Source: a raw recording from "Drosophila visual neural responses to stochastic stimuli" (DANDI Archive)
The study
The authors image neurons of the motion-detection circuit in the optic lobe of living fruit flies viewing visual stimuli. They alter ion channel expression in single cell types to ask how the timing of excitatory and inhibitory inputs relates to the speed tuning of motion detection.

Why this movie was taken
It is one of many recordings made to measure the responses of individual cell types. This is a female control fly with no manipulation listed (Mi1_GC6f). Mi1 neurons, excitatory medulla inputs to T4 cells, carry GCaMP6f, which brightens as calcium rises. Two-photon imaging, 930 nm excitation; one greyscale fluorescence panel. The clip covers raw frames 1-780 of 10105, four averaged per movie frame (195 frames, about 0.31 s each, 0 to 59.69 s). Times assume the stated 13 Hz; the series header says 3 Hz, taken to be an error. Averaging hides faster changes. Contrast is fixed, with 1 px smoothing and 2x enlargement. Stored frames appear already motion-corrected, so black margins and jumps may occur; bleaching is uncorrected. Horizontal stripes or uniform flicker are probably stray stimulus light. Scale, orientation and the stimulus shown are not recorded; the clip was not chosen for its content and may be uneventful.

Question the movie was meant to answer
Does calcium in Mi1 neurons of a control fly change over time during a visual stimulus session, and if so where and how fast?

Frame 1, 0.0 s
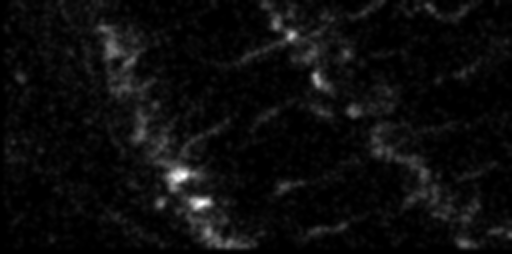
Mi1 neurons repeat once per column of the medulla, so each one reports brightness from roughly one point in visual space. From other work, light hyperpolarizes L1 cells, whose glutamate release otherwise inhibits Mi1 through chloride channels; GABA inputs also help shape the response, and Mi1 keeps responding when its own glutamate-gated chloride channel is removed (PMC6845231). When light rises, L1 releases less, Mi1 is relieved of inhibition, depolarizes and admits calcium, and its acetylcholine excites T4 dendrites in layer M10. T4 combines this input with differently timed excitation and inhibition to detect moving bright edges. The recording asks when and where that calcium rises in unmanipulated Mi1 cells, the baseline against which altered channel expression can be judged.

Here the Mi1 arbors form two ragged bands across the columns, joined by thin, roughly parallel neurites that run along each cell's axis between layers. The bands probably belong to two of the layers where Mi1 branches, M1, M5 and M9–10, but without orientation I cannot say which.

Most arbors and neurites are dim, consistent with low calcium. Two neighbouring clumps in one band are far brighter, and a few smaller spots stand out in the other. These columns may be active, or may simply hold more GCaMP6f or more membrane in the focal plane; only change over time can separate these.

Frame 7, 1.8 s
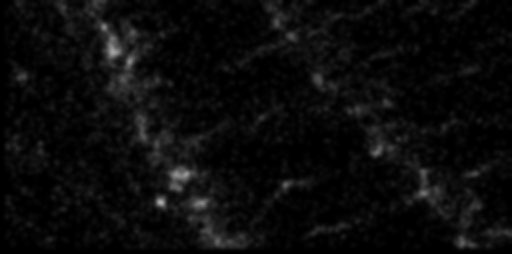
Calcium rises briefly in many Mi1 cells, then falls. By 0.3 s the second band brightens along its whole length, with several connecting neurites and the two bright clumps, while the middle of the first band barely changes. The second band loses about half of its rise by 0.6 s, while the clumps keep fading for more than a second, ending well below their starting level. So their earlier brightness was at least partly activity, not just more indicator or membrane.

A shared rise across columns would fit a brightness increase over much of the visual field, relieving many Mi1 cells of L1 inhibition together. But the faint background, where stray stimulus light might show, stays flat throughout, and some arbors are already high in the first frame. The cause may therefore be something just before or at the start of recording, perhaps the imaging laser coming on; both are guesses. The fall probably combines calcium clearance with GCaMP6f's own decay, so Mi1 voltage may have recovered sooner.

The small spot beside the clumps does not join the rise and is brighter at 1.8 s, so it behaves unlike the responding arbors. A slight focus shift could contribute.

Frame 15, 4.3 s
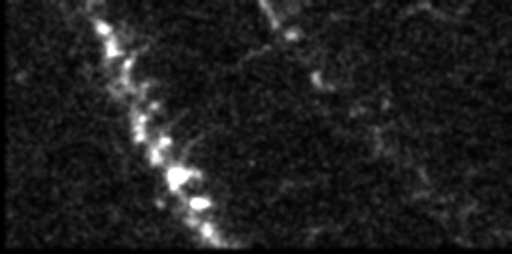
Calcium in the Mi1 cells stays low for about two seconds, then rises abruptly in many columns together. The arbors are still near their dim baseline at 4.0 s; by 4.3 s one whole band is brilliant, clump after clump, with the two prominent clumps strongest. Such a fast, near-synchronous rise fits relief from L1 inhibition when light increases. The faint background also lifts from 4.0 s, which it did not do in the earlier event; if this is stray stimulus light, it supports that reading but is far too weak to explain the arbor signal.

The pattern of columns differs from the earlier event. The middle of the first band, almost silent then, now responds strongly, whereas in the second band only a few clumps near one end brighten and the rest stay dim. Those dim arbors rose at 0.3 s, so their layer can admit calcium. Because the neurites cross between bands obliquely, they may belong to columns whose partner arbors lie outside the field and which this stimulus does not excite.

The small isolated spot again fails to join the surge, so it probably isn't part of a responding arbor.

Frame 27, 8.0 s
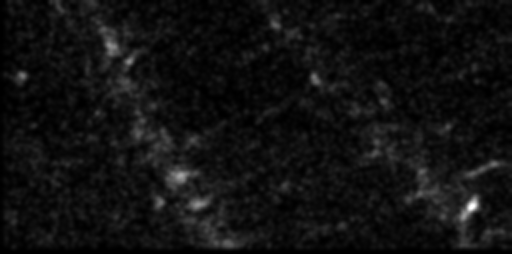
Calcium in the Mi1 cells falls as abruptly as it rose: the brilliant band loses most of its signal by 4.9 s and nears baseline by 5.5 s. The faint background stays raised through both times and drops only by 6.2 s. If it is stray stimulus light, Mi1 calcium decayed while the light was still on, so these cells signalled mainly the onset of light. L1's own adaptation could contribute, and in other work feedback inhibition from C2 cells also curtails Mi1's response to a flash (PMC13211874); calcium clearance and indicator decay set the tail.

From 7.4 s, over a second after the background drops, a single clump at the far end of the second band brightens, and by 8.0 s it is the strongest signal, joined by a neighbouring neurite. Other arbors barely change, and the background is still at its floor through 7.7 s, starting to lift only at 8.0 s. So the rise begins in the probable dark phase. It could be a delayed response to dimming, spontaneous activity or local stimulation; a focus shift could contribute. It did not occur in the dark stretch before 4.0 s, which followed no background drop.

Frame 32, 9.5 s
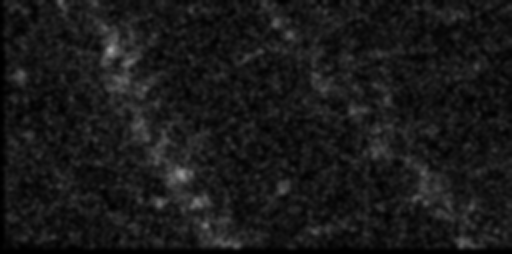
Mi1 cells repeat the response of 4.3 s: between 8.0 and 8.3 s calcium surges along the first band and in the same end of the second. It is still high at 8.6 s, has largely fallen by 8.9 s and is near baseline by 9.5 s. The surges at 4.3 and 8.3 s each come with a lift of the faint background that outlasts them, so a roughly 4 s light cycle probably drives both, through a transient response to light onset. The event at 0.3 s falls on the same grid but had no background lift and a different pattern of columns, so it may have had another cause.

Calcium also rises along a neurite running obliquely from the brightest clump toward the responding part of the second band. This suggests depolarization spreads between layers of one cell, and supports silent arbors belonging to columns outside the field.

The lone far-end clump does the opposite, fading as the others rise. Its rise during the probable dark phase could be spontaneous or opposite-polarity activity, perhaps in another cell.

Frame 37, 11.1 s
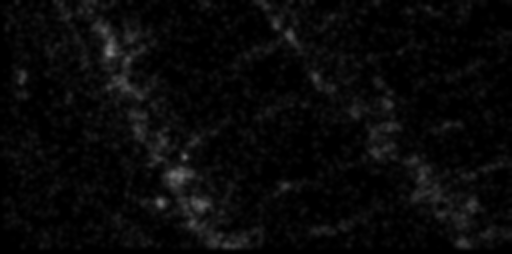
Mi1 calcium stays near baseline as the probable light phase ends, with no second surge. The faint background persists through 9.8 s and drops by 10.2 s, about 2 s after it rose, as in the previous cycle. If it is stray stimulus light, the cycle is roughly 2 s on and 2 s off, and Mi1 arbors respond to light onset but not offset. That fits L1 releasing more glutamate when light dims, which should inhibit Mi1. Any calcium drop below rest would be hard to see, because GCaMP6f reports poorly at low calcium and the background falls too.

Neurites between the bands look crisper only because that background is gone, so this is not renewed activity.

The far-end clump remains weak through 11.1 s. Its earlier rise began over a second after the background fell, so a delayed repeat is still possible. The small isolated spot only flickers from frame to frame, with no change that follows the light.

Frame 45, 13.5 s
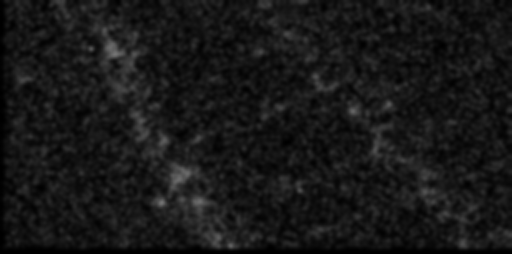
Mi1 cells repeat the population-wide calcium surge on the schedule the 4 s cycle predicted. Arbors are dim at 12.0 s, then brilliant at 12.3 s along the first band and the same end of the second. They stay high at 12.6 s and are near baseline by 13.5 s, while the background remains raised. The same columns respond as at 4.3 and 8.3 s, as expected if light onset relieves them of L1 inhibition.

The far-end clump repeats too: a neighbouring neurite brightens at 11.4 s, the clump peaks at 12.0 s, and it fades as the others surge. Its matching phase in two cycles makes my spontaneous-activity suggestion less likely. A slow dark-phase response or local stimulation fits better, though whether this cell is Mi1 remains unclear.

The oblique neurite from the brightest clump is stronger at 12.6 s than at 12.3 s, while the arbors are already saturated or fading. Calcium probably enters mainly at arbors and builds more slowly in the shaft, though a focus shift could mimic this.

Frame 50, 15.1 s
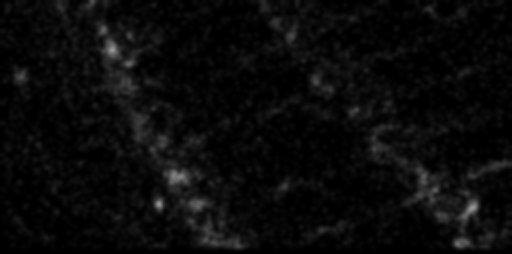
Mi1 cells stay quiet as the probable light phase ends: the background falls at about 14.2 s, two seconds after it rose, and neither band produces a second surge. This is the third cycle without a visible offset response in the arbors that surge.

The far-end cell becomes active again in the dark phase. A neurite running away from the band brightens by 14.8 s, and by 15.1 s the clump and a smaller neighbour at the field edge rise too, while other arbors stay near baseline. This third repeat, on the same 4 s schedule, makes spontaneous activity unlikely and a chance focus shift less so.

The rise follows the background drop by roughly 0.6–0.9 s, which seems late for a direct response to dimming. Slow recovery from inhibition, or a local stimulus reaching that column later, would fit better, but both are guesses. Because neurite and clump rise together, the signal probably spans one cell, though its identity as Mi1 remains unproven.

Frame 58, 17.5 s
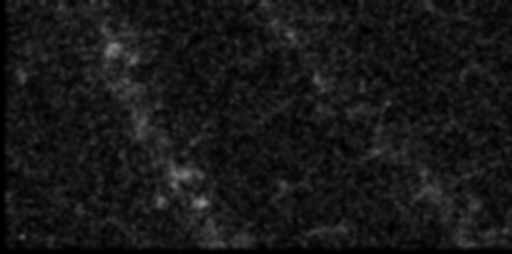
Mi1 cells respond to light onset for a fourth time: calcium surges between 16.0 and 16.3 s in the same columns, stays high at 16.6 s and is near baseline by 17.2 s, with the background still raised. The response is weakening in part of the first band: arbors in its middle, which do not saturate, now rise only about two-thirds as much as at 4.3 s, from an unchanged baseline. Adaptation could do this, or a slow focus shift, because second-band arbors have not declined in step; the brightest clumps are saturated and cannot tell.

The far-end cell again does the reverse. Its clump strengthens through 15.4 and 16.0 s, then drops sharply as the others surge; its neurite fades more slowly. A drop locked to light onset suggests light inhibits this cell. It may be an Mi1 cell whose receptive-field center misses the stimulus, leaving its antagonistic surround to drive it: released in the dark, suppressed by light. A different cell type remains possible.

A looping neurite beyond the second band also brightens with the surge. If it is a fiber leading to a cell body, the second band is probably distal, perhaps M1.

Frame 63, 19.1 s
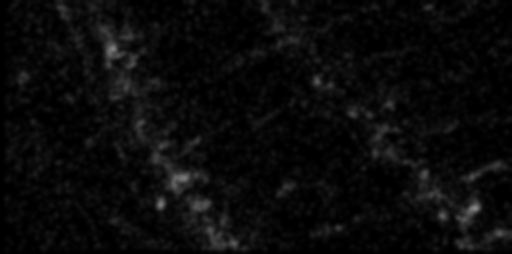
The far-end cell enters its fourth dark-phase rise, while the Mi1 arbors that surge at light onset stay near baseline and again show no offset response. The background falls between 17.8 and 18.2 s. The cell's neurite is discernible by 18.5 s, its clump brightens clearly by 18.8 s, and both are stronger at 19.1 s, along with a process at the field edge. Similar timing in a compact clump and its neurite continues to favor calcium entry in one cell over a focus shift.

The clump stays weak through the late light phase, well after calcium in the other columns has decayed. So suppression probably lasts as long as the light does, rather than following the brief Mi1 surge. A surround that stays active during light could do this, as could a cell simply excited by dimming. The lag here is only about 0.3–0.6 s, against 0.6–0.9 s in the last cycle and over a second in the first two, so the delay varies and cannot separate a direct response to dimming from slow release.

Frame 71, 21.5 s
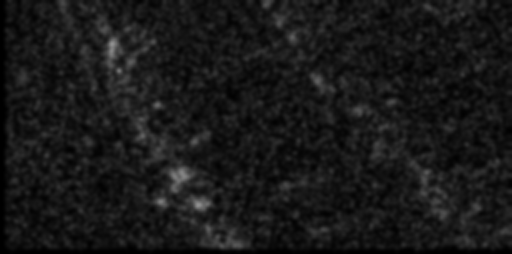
The Mi1 columns answer light onset for a fifth time: calcium surges between 20.0 and 20.3 s, stays high at 20.6 s and is near baseline by 21.2 s, with the background still raised. The looping neurite brightens and fades with them, so it probably belongs to a responding cell. Arbors in the middle of the first band again rise less, by now about 40% below their height at 4.3 s relative to baseline, so adaptation or a slow focus shift continues there.

The far-end clump peaks beforehand, along with a process at the field edge, and both drop sharply by 20.3 s. Its neurite is also strongest at 20.0 s but fades over several frames. Light probably shuts calcium entry throughout, with slower clearance in the neurite, perhaps because it has less membrane for its volume. The dark-active territory could span more than one cell.

The small isolated spot shows no change beyond its frame-to-frame flicker as the surge passes, so it takes no visible part in either response.

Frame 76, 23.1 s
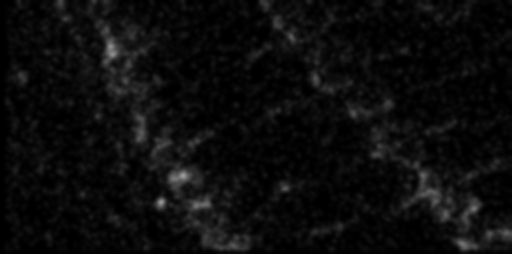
The far-end cell begins a fifth dark-phase rise, while the first band and the light-responsive end of the second stay near baseline, again with no offset surge. The background falls between 21.8 and 22.2 s. The process at the field edge is distinguishable by 22.2 s, the far-end clump strengthens from 22.5 s, and its neurite is clear by 22.8 s. This gradual build-up, against the abrupt loss at light onset, fits slow release from inhibition, though slow calcium accumulation under steady excitation could look similar.

By 23.1 s a branched arbor beside the clump also brightens modestly. It may belong to a second dark-active column, favoring a patch of cells sharing surround-like input over one odd cell. One frame is weak evidence, however, and a small focus shift could contribute.

The small isolated spot shows no steady recovery through the dark phase, so there is no sign that light suppresses it.

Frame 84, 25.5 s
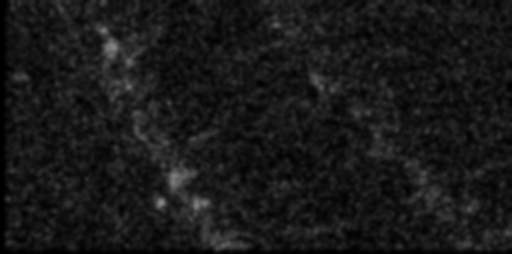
Mi1 columns answer light onset a sixth time, again about 4 s after the last: calcium surges between 24.0 and 24.3 s in the same arbors and the looping neurite, stays high at 24.6 s and is near baseline by 25.2 s, while the background remains raised. The response therefore still marks the onset rather than the duration of light. In other work Mi1 held a sustained plateau during a full-field flash (PMC13211874); here little or none is visible, perhaps because the stimulus is different or the plateau is too small to see.

The dark-active cell peaks at 24.0 s in both clump and neurite, then its clump falls sharply as the others surge. The branched arbor beside it is also clearer at 24.0 s and weaker after onset, despite the higher background. This strengthens the case for a second dark-active column, and so for a shared input, such as surround inhibition, over one odd cell.

The small isolated spot is weaker at 24.0 and 24.3 s and back by 25.5 s. No such dip has recurred reliably at earlier onsets, so flicker or a focus shift is the likelier reading than brief inhibition.

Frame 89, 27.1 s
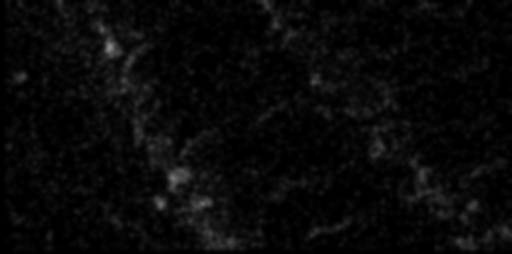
The Mi1 columns rest as the light phase probably ends for a sixth time. The background is still raised at 25.8 s, mostly gone at 26.2 s and at its floor by 26.5 s. The arbors that surge at light onset show no second rise, so their calcium continues to report brightening but not dimming.

The far-end territory recovers more slowly than in the previous two cycles. By 27.1 s, small processes near the field edge may be slightly brighter despite the lower background, but that area barely exceeds frame-to-frame flicker, about 0.9 s after the background fell; in the two cycles before, its clump had clearly brightened by then. Slow release from light-driven inhibition may be starting, with its strength or timing varying between cycles; a slight focus shift could also hide it. The neurites crossing between bands mainly gain contrast from the lost background.

The small isolated spot fluctuates without a trend through the change of light.

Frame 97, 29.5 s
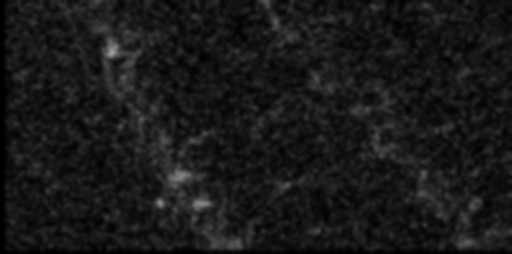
The Mi1 columns answer a seventh light onset, with calcium surging between 28.0 and 28.3 s, still high at 28.6 s and near baseline by 29.2 s while the background stays raised. The oblique neurite from the brightest clump is again stronger at 28.6 s than at 28.3 s, as it has been at every onset so far, and the looping neurite is slightly so. One compact arbor in the second band is already weakening, but arbors near the other end of the first band also still climb. The repeat argues against a chance focus shift in the oblique neurite, yet late peaks are not confined to thin neurites, so calcium entering at arbors and filling the shafts is only part of the explanation.

The far-end cell did recover in the dark after all: its clump and neurite are clear by 28.0 s, though less bright than in earlier cycles. The clump drops at onset and the neurite more slowly, so light-driven suppression still holds; its weaker rebound suggests variable excitation or focus.

The small isolated spot shows no dip at this onset.

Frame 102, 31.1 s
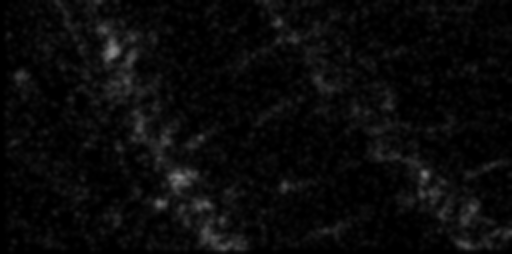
The Mi1 arbors rest through a seventh light-to-dark transition. The background begins falling by 30.2 s and reaches its floor by 30.5 s, yet the first band and the light-responsive end of the second produce no surge. The lack of any offset response still fits L1 releasing more glutamate in the dark and holding Mi1 inhibited.

The dark-active territory is only beginning to recover, much as slowly as in the last cycle. Its far-end clump is slightly above its light-phase level by 31.1 s, about 0.9 s after the background fell, while its neurite and neighbouring arbors mostly look sharper because that background is gone. So small a gain cannot yet show whether several processes are released from inhibition together.

The small isolated spot fluctuates without a trend and still shows no recovery tied to darkness.

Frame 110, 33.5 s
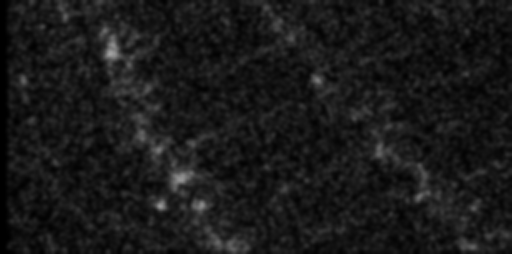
Mi1 columns answer an eighth light onset: calcium surges between 32.0 and 32.3 s in the same arbors, stays high at 32.6 s and is near baseline by 33.2–33.5 s, with the background still raised at 33.5 s. The oblique and looping neurites again strengthen at 32.6 s, but so do several first-band arbors, while a compact second-band arbor weakens. Delay therefore varies among arbors too, so arbor-to-shaft filling cannot be the whole explanation; layer differences or small focus shifts may contribute.

The dark-active territory is bright just before onset, in both clumps and neurites, with the process at the field edge stronger than in any earlier cycle. This time its neurite drops by 32.3 s while one clump remains partly bright until 32.6 s, so the slower fading of the neurite seen in most cycles is not a fixed rule. Light-driven suppression itself holds.

The small isolated spot is briefly brighter at 32.0 s and back to its usual level by 32.3 s. Its fluctuations have not followed earlier light onsets consistently, so this is no evidence of inhibition.

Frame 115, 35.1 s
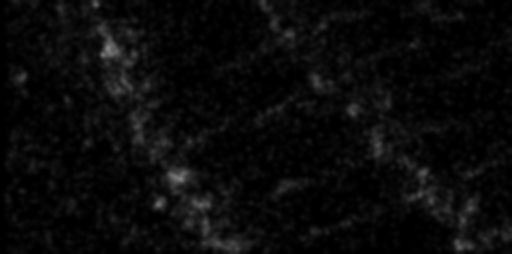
The Mi1 arbors that surge at light onset stay at rest through an eighth light-to-dark transition, still without an offset response. The background is raised at 33.8 s, mostly gone by 34.2 s and at its floor by 34.5 s. The first band only flickers from frame to frame, with its brightest clumps holding steady. This fits Mi1 being kept inhibited as L1 releases more glutamate in the dark.

The dark-active territory begins another modest recovery. Its neurite toward the field edge stands out by 34.8 s, and by 35.1 s the far-end clump and the process at the field edge are slightly brighter despite the lower background. The gradual start again suggests slow release from light-driven inhibition, although better contrast and slight focus shifts exaggerate or blur so small a gain.

The small isolated spot does not change with the transition.

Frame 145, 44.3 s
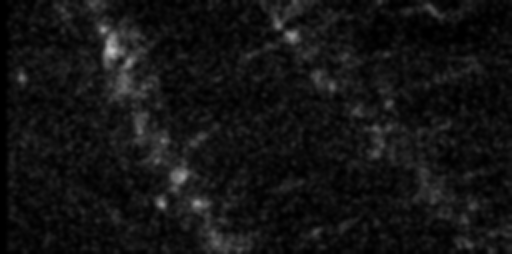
The Mi1 columns make one more full surge and then leave the 4 s rhythm. By 36.3 s calcium rises in the first band, the light-responsive end of the second and the looping neurite, peaking at 36.6 s as strongly as at earlier onsets and mostly gone by 37.2 s, with a slower tail at one end of the first band. The background rises with it, but only about half as far as before, and does not drop two seconds later. If it is stray stimulus light, a dimmer and lasting stimulus has replaced the flashes, and this surge marks its onset. The dark-active territory peaks just before, at 36.0 s, where the process at the field edge is the brightest yet, and then falls.

No surge comes at 40.3 s; arbors only fluctuate weakly until 43.4 s. At 43.7 s calcium rises together in the same columns, less strongly, and is falling by 44.3 s. The background had dipped at 42.5 s and recovered to its new level by 43.4 s, so a smaller increase in light may have driven this response. The circuit is still responsive; its drive has changed.

The far-end territory stays weak after 37 s, as expected if it needs a light-to-dark step or a sustained dark period to become active. The small isolated spot shows no consistent link to these rises.

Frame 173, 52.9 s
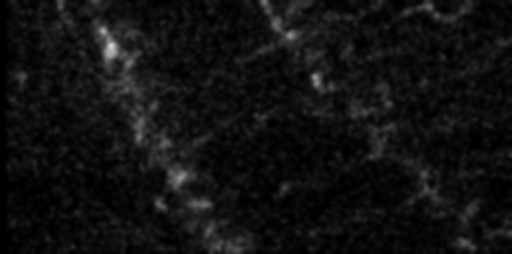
The Mi1 columns have settled into weak, fluctuating calcium, without the brilliant surges that ended by about 37 s. From 48.9 to 52.0 s the first band stays dim and its clumps fluctuate little more than they did in the earlier dark phases. Small or rapid brightness changes, smoothed by calcium and GCaMP6f, would look like this; faint horizontal stripes, if stray stimulus light, fit such flicker.

Calcium then climbs modestly between 52.0 and 52.9 s at one end of the first band, in a compact second-band arbor and in the neurite at its light-responsive end, and the looping neurite stands out. The same cells therefore remain excitable, but the rise is gradual and far below the early surges. The background sinks to about 8 units at 51.7–52.0 s and roughly doubles by 52.6 s, so a small increase in light probably drives the rise, as may have happened at 43.7 s; a focus shift is less likely because the same columns respond.

The far-end branched process shows no strong dark-phase rise, and the small isolated spot only flickers.

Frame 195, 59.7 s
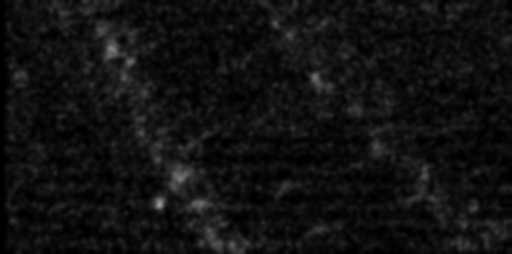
Calcium in the Mi1 columns rises once more and then settles back to weak fluctuation. After 52.9 s it dips slightly and peaks again at 53.8 s, in the first band, the light-responsive end of the second and the looping neurite, still well below the early surges, and it is gone by 55.7 s. Several arbors are briefly stronger together at 56.3 s, but this is lost by 56.6 s and barely exceeds flicker. No surge follows.

Both rises follow small increases in the background, at 53.5 and 56.0 s. Since 39 s, arbor calcium has tended to rise about 0.3 s after such increases (correlation about 0.46). If the background is stray stimulus light, these Mi1 columns are still reporting brightening together; the steps are now small and frequent, so the light rarely relieves whole columns of L1 inhibition strongly. Averaging and GCaMP6f's decay would smooth faster responses. Resting brightness of the first band has hardly changed, so bleaching does not explain the lost surges.

The far-end territory stays weak, as expected without sustained darkness. The small isolated spot is brighter at 59.7 s, but its flicker follows the arbors weakly in the same direction if at all, which gives no support for opposite-polarity activity.

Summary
Mi1 neurons relay brightness from each visual column to T4 motion detectors. From other work, light reduces L1's inhibitory glutamate, so Mi1 depolarizes and admits calcium, with GABA inputs also contributing (PMC6845231). Here, calcium surged together across the first arbor band and one end of the second nine times at 4 s intervals, from 4.3 s to about 36.5 s. An event at 0.3 s fell on the same grid, but had no background lift and a different pattern of columns, so it is not clearly part of the series. Most surges rose within one 0.31 s frame and neared baseline about 1 s later. A faint background, probably stray stimulus light, stayed raised for about 2 s in the first eight cycles; if so, Mi1 marked light onset, with no visible offset response. A far-end territory did the reverse, brightening in the probable dark phase and dropping at onset. At 36.3 s the background rose only about half as far and stayed there, so the last surge probably marks a change of stimulus. After it came weak, partly shared fluctuations and smaller shared rises at 43.7, 52.9 and 53.8 s.

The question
The movie partly answers it. Calcium clearly changes, in the first band, the light-responsive end of the second, and some connecting neurites. Frames at 4.0–5.5 s, 8.0–9.5 s and 32.0–33.5 s show the rise and decay, and the kymograph shows the repetition at one clump. The rise takes 0.3 s or less, limited by averaging; about 0.6 s after the first bright frame a quarter to a half of the rise remains, and by 0.9 s about a tenth or less, including GCaMP6f's own kinetics. These times depend on the assumed 13 Hz. Surges in the unsaturated middle of the first band weakened by about 40% between 4.3 and 20.3 s and recovered by 36.6 s, which could be adaptation or focus. After 39 s the arbors still tended to rise one frame after small background increases. Without the stimulus record, the link to light is inferred, and one control clip cannot establish speed tuning or any effect of channel expression.

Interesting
1. The far-end clump and neurite brightened about 0.6–1.5 s after the background fell and dropped as other columns surged (8.0–8.3 s and later cycles). They stayed dim in the first dark stretch, which followed no background drop. This could be Mi1 driven by its antagonistic surround, or another cell type. I am confident of the opposite phase, but not of its cause. Mapping receptive fields with local spots and labelling single Mi1 cells would test this.

2. The oblique neurite was stronger in the second surge frame than in the first at every onset from 4.3 to 32.3 s; the looping neurite was inconsistent, and some arbors also peaked late (28.6, 32.6 s). Calcium may enter at different rates in different compartments. My confidence is moderate for the delay and low for its cause. Faster single-cell imaging of all layers, alongside voltage imaging, would test this.

3. At 0.3 s the second band rose along its whole length, including arbors silent at every later onset, while the background stayed flat. These columns can respond, so the later stimulus probably missed them. The cause could be the imaging laser coming on or an event just before recording. My confidence in the pattern is high, in the cause very low. Starting recordings in darkness, with the stimulus off, would test it. The small isolated spot showed no consistent change at light onset.

